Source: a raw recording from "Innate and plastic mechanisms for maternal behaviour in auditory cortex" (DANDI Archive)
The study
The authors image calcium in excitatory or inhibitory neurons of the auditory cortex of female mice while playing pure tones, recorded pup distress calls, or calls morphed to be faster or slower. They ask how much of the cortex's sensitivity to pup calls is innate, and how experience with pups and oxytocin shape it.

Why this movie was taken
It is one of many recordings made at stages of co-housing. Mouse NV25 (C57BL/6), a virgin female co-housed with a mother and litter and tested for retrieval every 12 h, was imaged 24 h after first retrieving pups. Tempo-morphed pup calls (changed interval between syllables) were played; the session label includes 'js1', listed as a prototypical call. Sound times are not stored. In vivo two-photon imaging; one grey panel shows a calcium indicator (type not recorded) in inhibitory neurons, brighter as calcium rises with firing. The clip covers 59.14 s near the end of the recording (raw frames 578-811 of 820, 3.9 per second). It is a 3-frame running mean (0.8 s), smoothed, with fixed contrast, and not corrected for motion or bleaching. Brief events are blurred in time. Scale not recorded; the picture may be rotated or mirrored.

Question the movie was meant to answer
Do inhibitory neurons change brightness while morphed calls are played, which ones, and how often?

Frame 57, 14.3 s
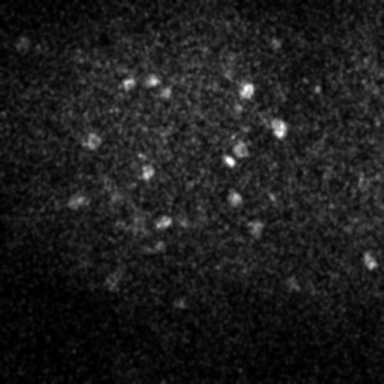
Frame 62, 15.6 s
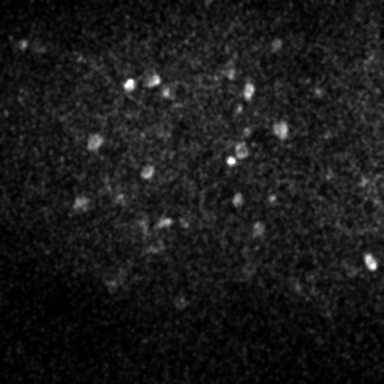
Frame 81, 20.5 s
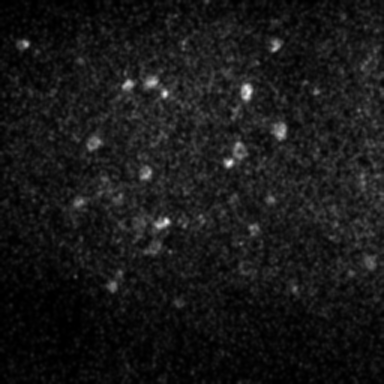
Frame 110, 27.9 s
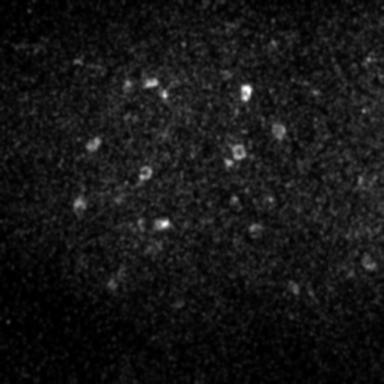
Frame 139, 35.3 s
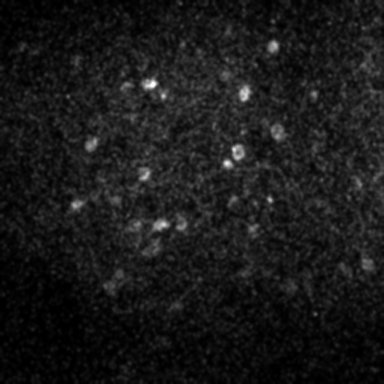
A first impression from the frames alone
The same set of faint bodies and processes appears at about 15-17 s and again at about 50-54 s, each time with strong cell activity. Frames: at 15.1-16.9 s a faint body above the neuron below and left of the topmost outlier, a spot beneath that neuron, a spot just above the central ring and a thin process beside the ring appear together. Much the same set returns at 50.4-54.0 s, and the faint body lingers to about 57 s. Both episodes include long rises in the right-edge and leftmost upper-left cluster cells. The notes suspect a depth shift only for about 49-53 s. Inference: either the tissue reached the same displaced depth twice, as in two movement bouts, or one hidden ensemble with its dendrites was active twice. Running is known to change auditory cortex interneuron firing, so displacement and real activity could share a cause. If depth is involved, the 14-18 s amplitudes need the same caution as the later ones.

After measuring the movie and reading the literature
Faint inhibitory structures brighten together twice, cause unsettled
In a mouse hearing pup calls, one faint cell body and two small spots in auditory cortex brightened together twice, 36 seconds apart and alongside a wider rise in calcium signal; the same cells being active twice fits a little better than the tissue slipping to the same depth twice, but the recording cannot settle it.

The clip shows inhibitory neurons in the auditory cortex of a virgin female that had recently begun retrieving pups. The first reader noticed faint structures near the central ring-shaped cell at about 15-17 s and again at 50-54 s.

What cannot be tested comes first: there is no calcium-independent label, depth stack, running, pupil or sound record, so activity and depth cannot be separated with confidence.

Three of the four named structures come back in both episodes. A dim body, a spot beneath the neighbouring neuron and a spot above the ring brighten at frames 58-67 and around 197-208, at positions agreeing within 1-3 pixels. In a blind test, 2 of 108 faint peaks chosen from quiet frames rose strongly in both episodes, the body among them; the two spots did not pass. The thin process is clear only the second time. All three have faint quiet peaks at the same places. A second body joins only later, and a third flash at frames 145-153 recruits part of the set. The set is similar, not identical.

Did the tissue reach one depth twice, or were cells active twice? The image moves by about one pixel in both episodes, but the same offset at frames 72-80 and 155-158 comes without the body. Fine background texture changes little in common between the episodes, 0.04-0.10 by two baselines, no more than the first episode shares with other windows. An artificial plane mixed in at 30% gave 0.27-0.42. A small shift would escape. Only one peak falls by a quarter in both episodes, and two cells rise in the first and fall in the second.

Both episodes carry a neuropil rise of about 10%. Cell changes agree (rho 0.43 over 66 peaks, limit 0.24), but a stricter time-shift test gives p 0.05, and 0.08 without the named and largest structures. I therefore lean to repeated activity at about even odds.

Two results point the other way for the second episode. Four cells dim together at about frames 193-204, and its texture resembles that of the third flash (0.11-0.20). A depth shift there is quite possible, so amplitudes at 49-53 s need caution. A large shift at 14-18 s is not supported.

Mixed arousal effects on auditory cortex interneurons (PMC10216262) and running-linked depth artefacts (PMC7318612) are both published. The source paper could not be opened. This is an ordinary observation, useful mainly as a warning.

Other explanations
1. SAME DISPLACED DEPTH TWICE (about 20%).
FOR: about +1 px lateral shift in both; a thin process; small shared texture change (0.07-0.10).
AGAINST: that value is no higher than E1 with frames 72-80 (0.11), the third flash (0.10) or late frames (0.09), so it is not special to E2. Against a different baseline it was 0.04, null sd 0.05. An artificial second plane mixed into quiet blocks gave 0.09-0.25 at 20% and 0.27-0.42 at 30%, so a large shared plane change should show; a small one would not. Of peaks falling more than 25% (5 in E1, 7 in E2) only 1 fell in both; the right cell and ring satellite rise in E1 and fall in E2.

2. DEPTH SHIFT IN E2 ONLY, or shared between the third flash and E2, on top of real activity (about 25%).
FOR: synchronous dips at 193-204 while the process shows best; texture shared by E2, the third flash and late frames.
AGAINST: the body is brightest as the dips recover (203-212); suppression of some interneurons and slow change over time could look alike.

3. CHANCE OR NOISE (about 2% for the body, more for the process in E1). The body passes a blind test; the two spots rest on chosen positions.

4. LATERAL REGISTRATION ERROR (about 3%): the same offset without the features at 72-80 and 155-158 argues against it.

Sound-evoked and movement-evoked activity cannot be separated.

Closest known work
NEAREST: PMC7318612 (passages opened). Axial shifts of microns during running in mouse V1 make small structures brighten or dim; two running bouts in 60 s lowered one ROI and raised another, and correction changed apparent correlation with running. Same: two episodes in about a minute, small structures, opposite changes. Differs: V1 boutons, with a vessel marker and z-stack. Left as new here: only that a similar ambiguous pattern occurs in inhibitory auditory cortex cells of this recording.

PMC10216262 (passages opened): individual SOM and non-SOM auditory cortex neurons are positively or negatively modulated at transitions to high arousal. Differs: pupil and running measured; no pup calls.

PMC10499203 (passages opened): locomotion affects excitatory auditory cortex neurons in diverse ways and raises ongoing activity. Differs: excitatory cells.

PMC6751373 (search abstract; passage search returned no match): movement and VIP activation in auditory cortex. PMC6338468 and PMC8376248 (abstracts only): neuropil of striatal interneurons follows collective firing; ensembles recur in visual cortex.

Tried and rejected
- ROI for the spot beneath at (241,109) was off target; re-centred.
- Process ROI and first line missed the process; the later line was fitted on E2, so biased towards E2.
- Whole-image difference correlation (0.31; 0.36 outside cells) dropped: shared baseline and broad brightening.
- Change-map rho 0.52 replaced by split-baseline, quiet-selected values, which are weaker.
- Automatic search for new spots outside persistent cells: none recurrent in main; its mask hides the named features.
- Source Methods on motion, running or anaesthesia could not be checked.

